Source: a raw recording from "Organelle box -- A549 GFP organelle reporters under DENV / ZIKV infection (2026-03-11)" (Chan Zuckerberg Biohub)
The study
Live human A549 lung adenocarcinoma cells, each well carrying one GFP-tagged organelle marker, were imaged in 3D every 6 h on a spinning-disk confocal with dengue virus, Zika virus or no virus (two control wells). The collection allows organelles and cell shape to be compared across these conditions.

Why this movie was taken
It is one of 17 uninfected LAMP1 fields (wells A2, B2), a baseline for the dengue (C2) and Zika (D2) fields. Left, grey: GFP-tagged LAMP1, a lysosome marker, as a maximum projection that may not span the whole cell depth; gamma 0.7, brightest parts can saturate. Right, grey: label-free phase of the same field, one plane, reconstructed from brightfield. 0.353 µm per pixel. Four frames, at 0, 6, 12 and 18 h after the first; filming began a few hours after virus was added to the infected wells. Cells can move, divide or detach unseen between frames. Contrast is fixed across the set; bleaching, drift and focus are uncorrected. No channel reports infection, and the virtual-stain channels are not shown. The field was not chosen for what it shows and may be uneventful.

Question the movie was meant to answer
In uninfected cells, what do the LAMP1 signal's distribution and brightness, and the cells' shape, number and position, look like over 18 h, and does any of it change?

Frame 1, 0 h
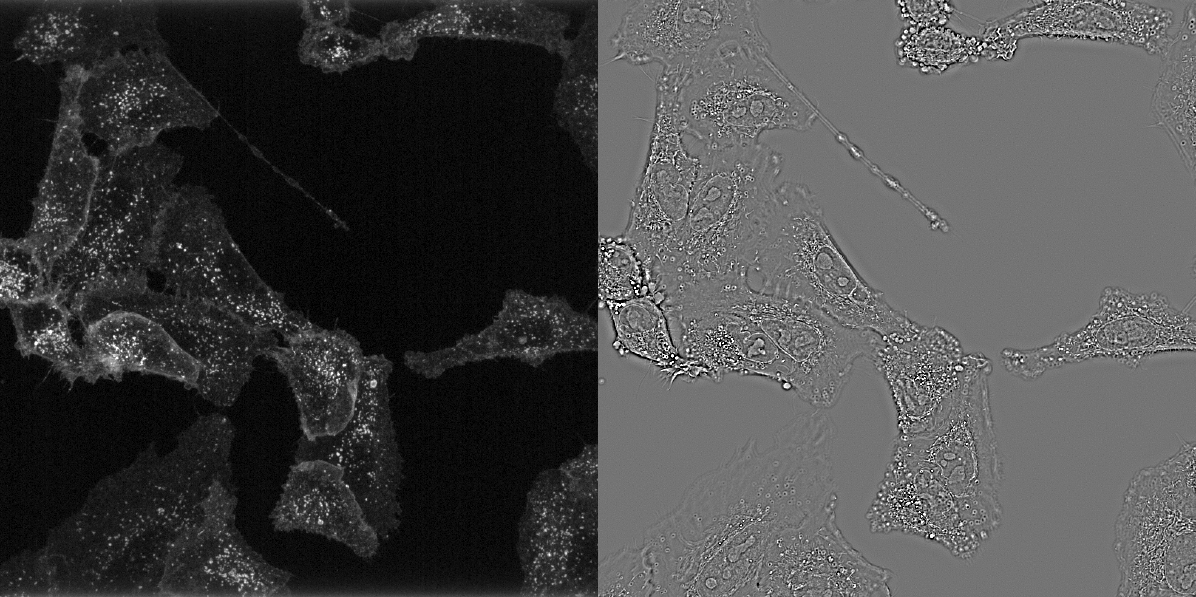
These A549 cells, lung adenocarcinoma cells of alveolar epithelial origin, carry GFP on LAMP1, a glycoprotein of late endosomal and lysosomal membranes. New LAMP1 leaves the Golgi and reaches lysosomes directly or by way of the plasma membrane and endocytosis. Lysosomes then move along microtubules, kinesins carrying them outward and dynein back toward the nucleus, so their spread is known to reflect nutrient and signalling state. Dengue and Zika enter by endocytosis and can perturb degradative traffic; these uninfected cells show how much the compartment and the cells vary without virus.

The culture is now sub-confluent and adherent, with a loose island beside open substrate and several more isolated cells. Most cells are flat, with interphase nuclei and distinct nucleoli in phase, and none is clearly in mitosis. LAMP1 marks many separate puncta, clustered beside the nucleus in some cells and dispersed in others. A fainter signal outlines cell margins and fine protrusions, consistent with a surface pool, perhaps enlarged by tagged-protein expression. Compact cells look brighter, through expression or simply greater thickness in projection. One cell at the top of the island extends a long, beaded process into empty space, probably a retraction tail left by migration, although one frame cannot show its direction.

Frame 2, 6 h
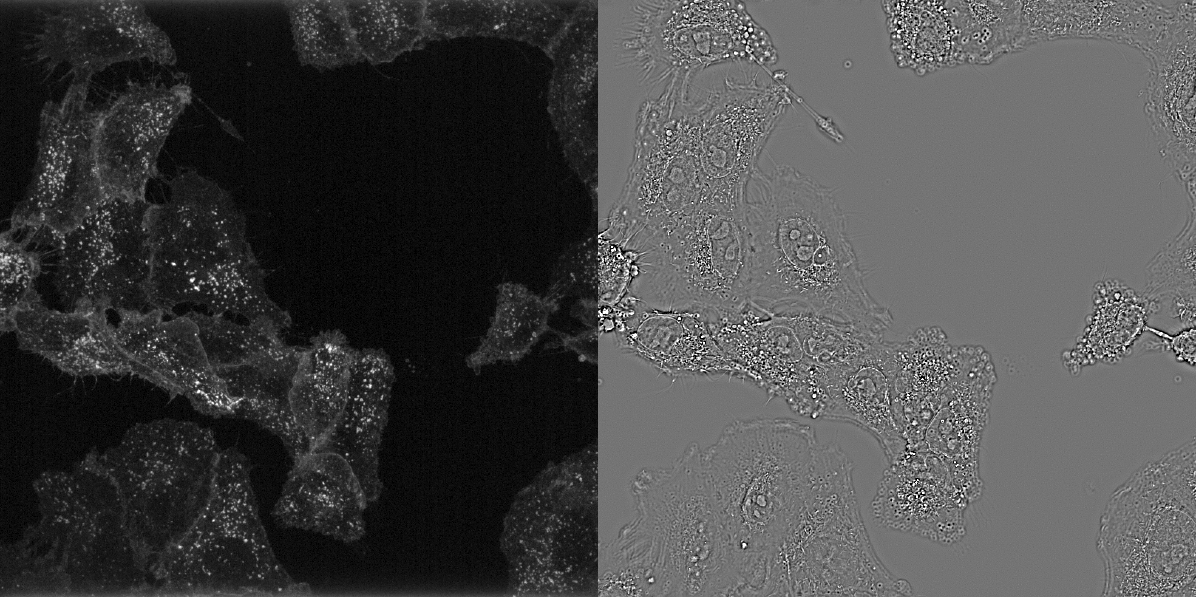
The uninfected cells are remodelling and migrating, while the lysosomal compartment keeps its punctate organisation. The cell at the top edge has drawn in more than half of its long process, from about 88 to 38 µm, leaving a swollen end and a hair-fine fibre ahead of it along the old path. Actomyosin contraction probably followed release of the tip's adhesions. The cell's nucleus has not moved away from the tip, so a failed forward extension fits as well as a trailing tail. Compact cells at the upper right spread. The broad lower cells lose their one contact with the island, yet the gap between them narrows elsewhere.

The isolated cell on the right has become compact, joined by a thin strand to a cell at the field edge. This could be a stretched contact, a retraction fibre or a late cytokinetic bridge; division was not captured. Faint LAMP1-positive specks lie where its outer lobe had been, probably membrane left on the substrate.

Puncta are about as many as before, but LAMP1 signal per covered area is about 12% lower, too little to separate biology from bleaching or flattening. Puncta now concentrate toward one end of a cell along the island's lower margin, perhaps through transport or simply crowding as it narrows.

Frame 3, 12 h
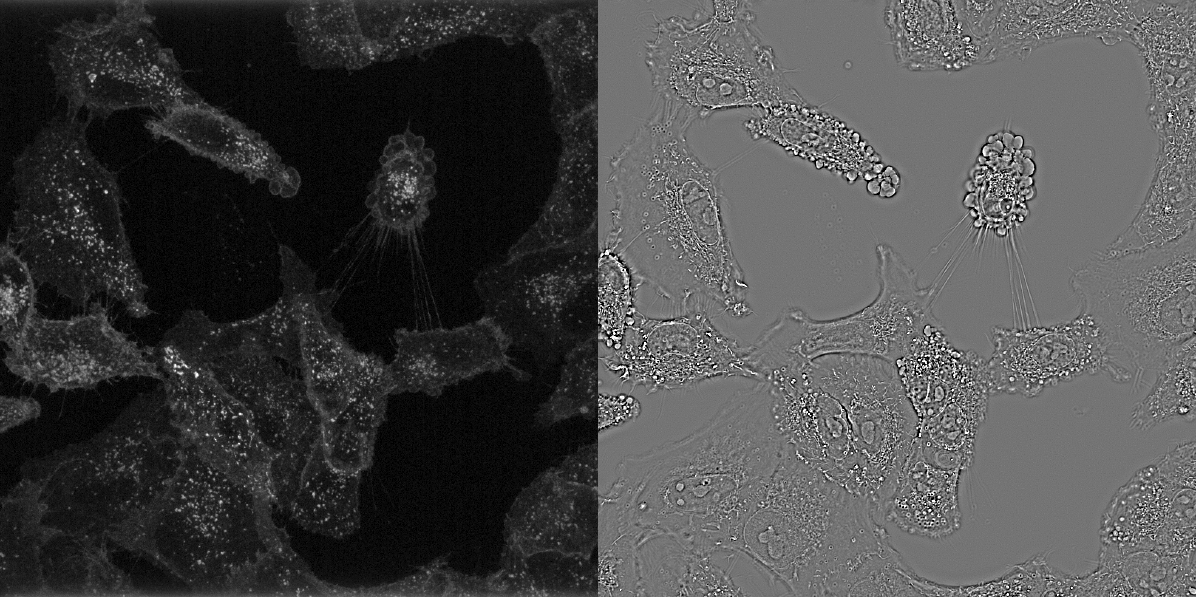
The uninfected cells have rearranged substantially: the island has opened up, while its lower cells have spread and closed the gap to the broad cells beneath. A large area occupied at 6 h is now bare. Faint LAMP1-positive specks lie almost entirely within the former outline of the island's broad triangular cell, so they are probably membrane it left behind.

A rounded, heavily blebbing cell now sits in formerly open space, tied by straight fibres toward two sites among the cells below. It is probably that triangular cell, now almost 70 µm away: both carry a round, LAMP1-poor body about 6 µm wide with a central dot, pressed against the nucleus. The fibres look like retraction fibres from contraction out of a more spread shape. Cortical actomyosin probably drives the blebs. An outlined nucleus argues against mitotic rounding, leaving contractile motility or early death. LAMP1 puncta remain distinct, clustered centrally, with only the surface pool outlining the blebs.

An elongated, blebbing cell now lies along the former process's path. If it is the cell that owned the process, the process may have pointed forward, but a neighbour could equally have moved there.

LAMP1 stays punctate. Signal per covered area is about a fifth below the first frame while the cells cover more substrate, so spreading or bleaching could account for it.

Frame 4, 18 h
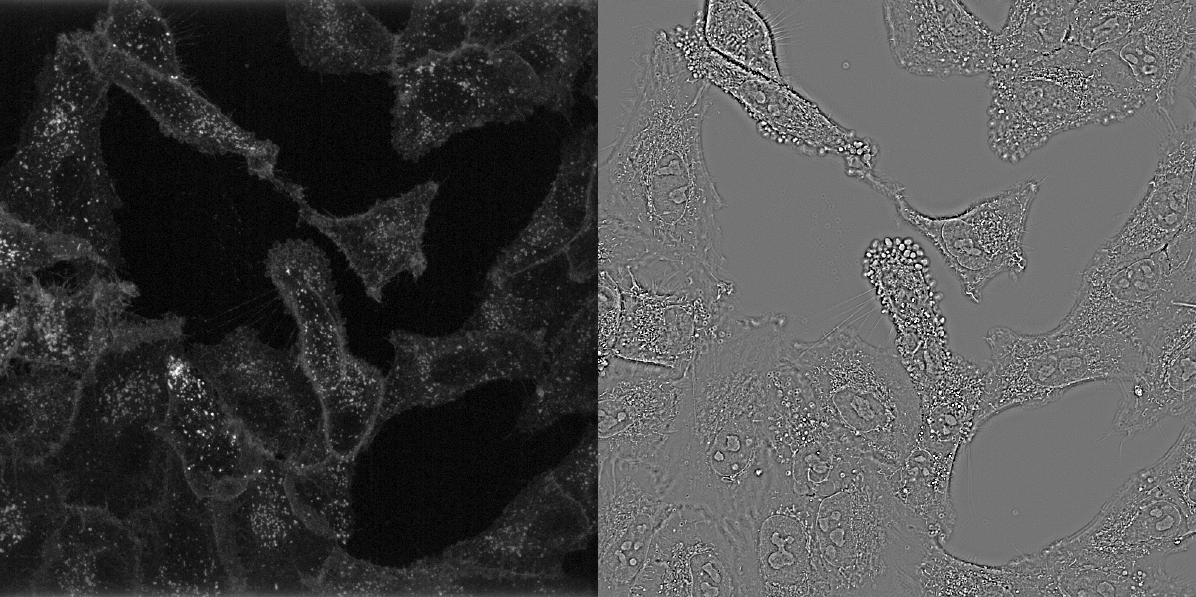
The uninfected cells keep exchanging compact, blebbing shapes for spread ones and now fill more of the substrate: LAMP1-marked cover rises from about 54 to 64% of the field, the largest step so far, with broad cells crowding the lower part. Spreading, division and entry from outside could all contribute.

The rounded blebbing cell is gone from its earlier position, and a flat, angular cell with a visible nucleus lies close by. If it is the same cell, its cortex relaxed and it re-adhered, favouring contractile blebbing over early death. The round body beside the earlier nucleus is not visible in it, however, so the match is uncertain; the cell may have joined the upper-right group.

A thin strand joins the flat cell to the elongated cell, perhaps a new contact or a stretched tail; no division was captured. Below, a column-shaped cell carries blebs at its free end, only about 5 µm from where a flat lobe ended at 12 h. Straight fibres fan from its flank toward ground that a flat cell had covered, so the column probably formed by contraction rather than by a bleb-driven advance. The membrane specks persist on the bare substrate.

One lower cell keeps its dense end cluster of lysosomes, so such polarity can last for hours. LAMP1 stays punctate, but signal per covered area is about a quarter below the first frame, as punctum number holds steady.

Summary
A549 cells are adherent, motile epithelial cancer cells. Actomyosin contraction and adhesion set their shape, while microtubule motors position lysosomes within it. Here the lysosomal compartment kept its punctate form while the cells around it remodelled extensively.

At 0 h a loose island bordered open substrate, and one cell extended a long, beaded process; some compact cells at the field edges were already blebbing. By 6 h that process had more than halved, a right-hand cell had become compact, and the gap between the island and the lower cells had mostly narrowed. By 12 h the island had opened, its lower cells had joined the broad cells beneath, and a rounded, blebbing cell hung on retraction fibres. A round body beside its nucleus suggests it was the island's triangular cell, contracted and displaced by almost 70 µm. An elongated, blebbing cell lay along the process's former path. By 18 h the rounded cell was gone, a flat cell lay nearby, and a column-shaped cell carried blebs at its free end. The flat cell may be the rounded one re-spread, but 6 h gaps leave this unproven. No division or death was captured.

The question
Partly answered. In all four frames LAMP1 is in discrete puncta, clustered or dispersed from cell to cell, over a faint surface pool. Signal per covered area falls steadily, by about a quarter over 18 h, and the brightest puncta dim similarly. Punctum number and total signal stay nearly level as cover rises from about 45 to 64% of the field. Three other uninfected fields, from both control wells, also lose about 11 to 24% per covered area. Bleaching, flattening and lower expression cannot be separated, so this is a baseline trend to allow for in infected fields, not evidence of lysosome loss. Shape and position change markedly, most clearly between 6 and 12 h; cover rises most from 12 to 18 h. Visible nuclei rise from roughly 18 to 27 by eye, but division and entry from outside cannot be separated. Blebbing, rounding and lysosome clustering occur without virus; how often needs the other control fields.

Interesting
1. Blebs concentrate at one end of the elongated cell (12 h) and the column-shaped cell (18 h). The column's end barely passes an earlier flat lobe, and fibres trail from its flank, so local contraction fits better than bleb-driven protrusion there. The elongated cell is undecided. Minute-scale imaging of actin and myosin, with and without blebbistatin, would test it.

2. A lower cell holds dense, bright LAMP1 puncta at one end at 12 and 18 h. A similar cluster at 6 h may belong to another cell. This could be sustained dynein-driven positioning or enlarged, immobile late endosomes. I am fairly confident of the cluster, not of its cause. Tracking with a centrosome marker and a pH-sensitive dye, plus nocodazole, would help.

3. Faint LAMP1-positive specks lie on substrate the triangular cell had vacated at 12 h and hold their places at 18 h; others mark the right-hand cell's former lobe at 6 h. They are probably cell-derived and adherent. They could be torn retraction fibres, the migrasomes that form on such fibres (PMC11081009), or secreted vesicles; confidence in any one is low. Faster imaging with tetraspanin-4 and a membrane dye, then electron microscopy, could distinguish them.

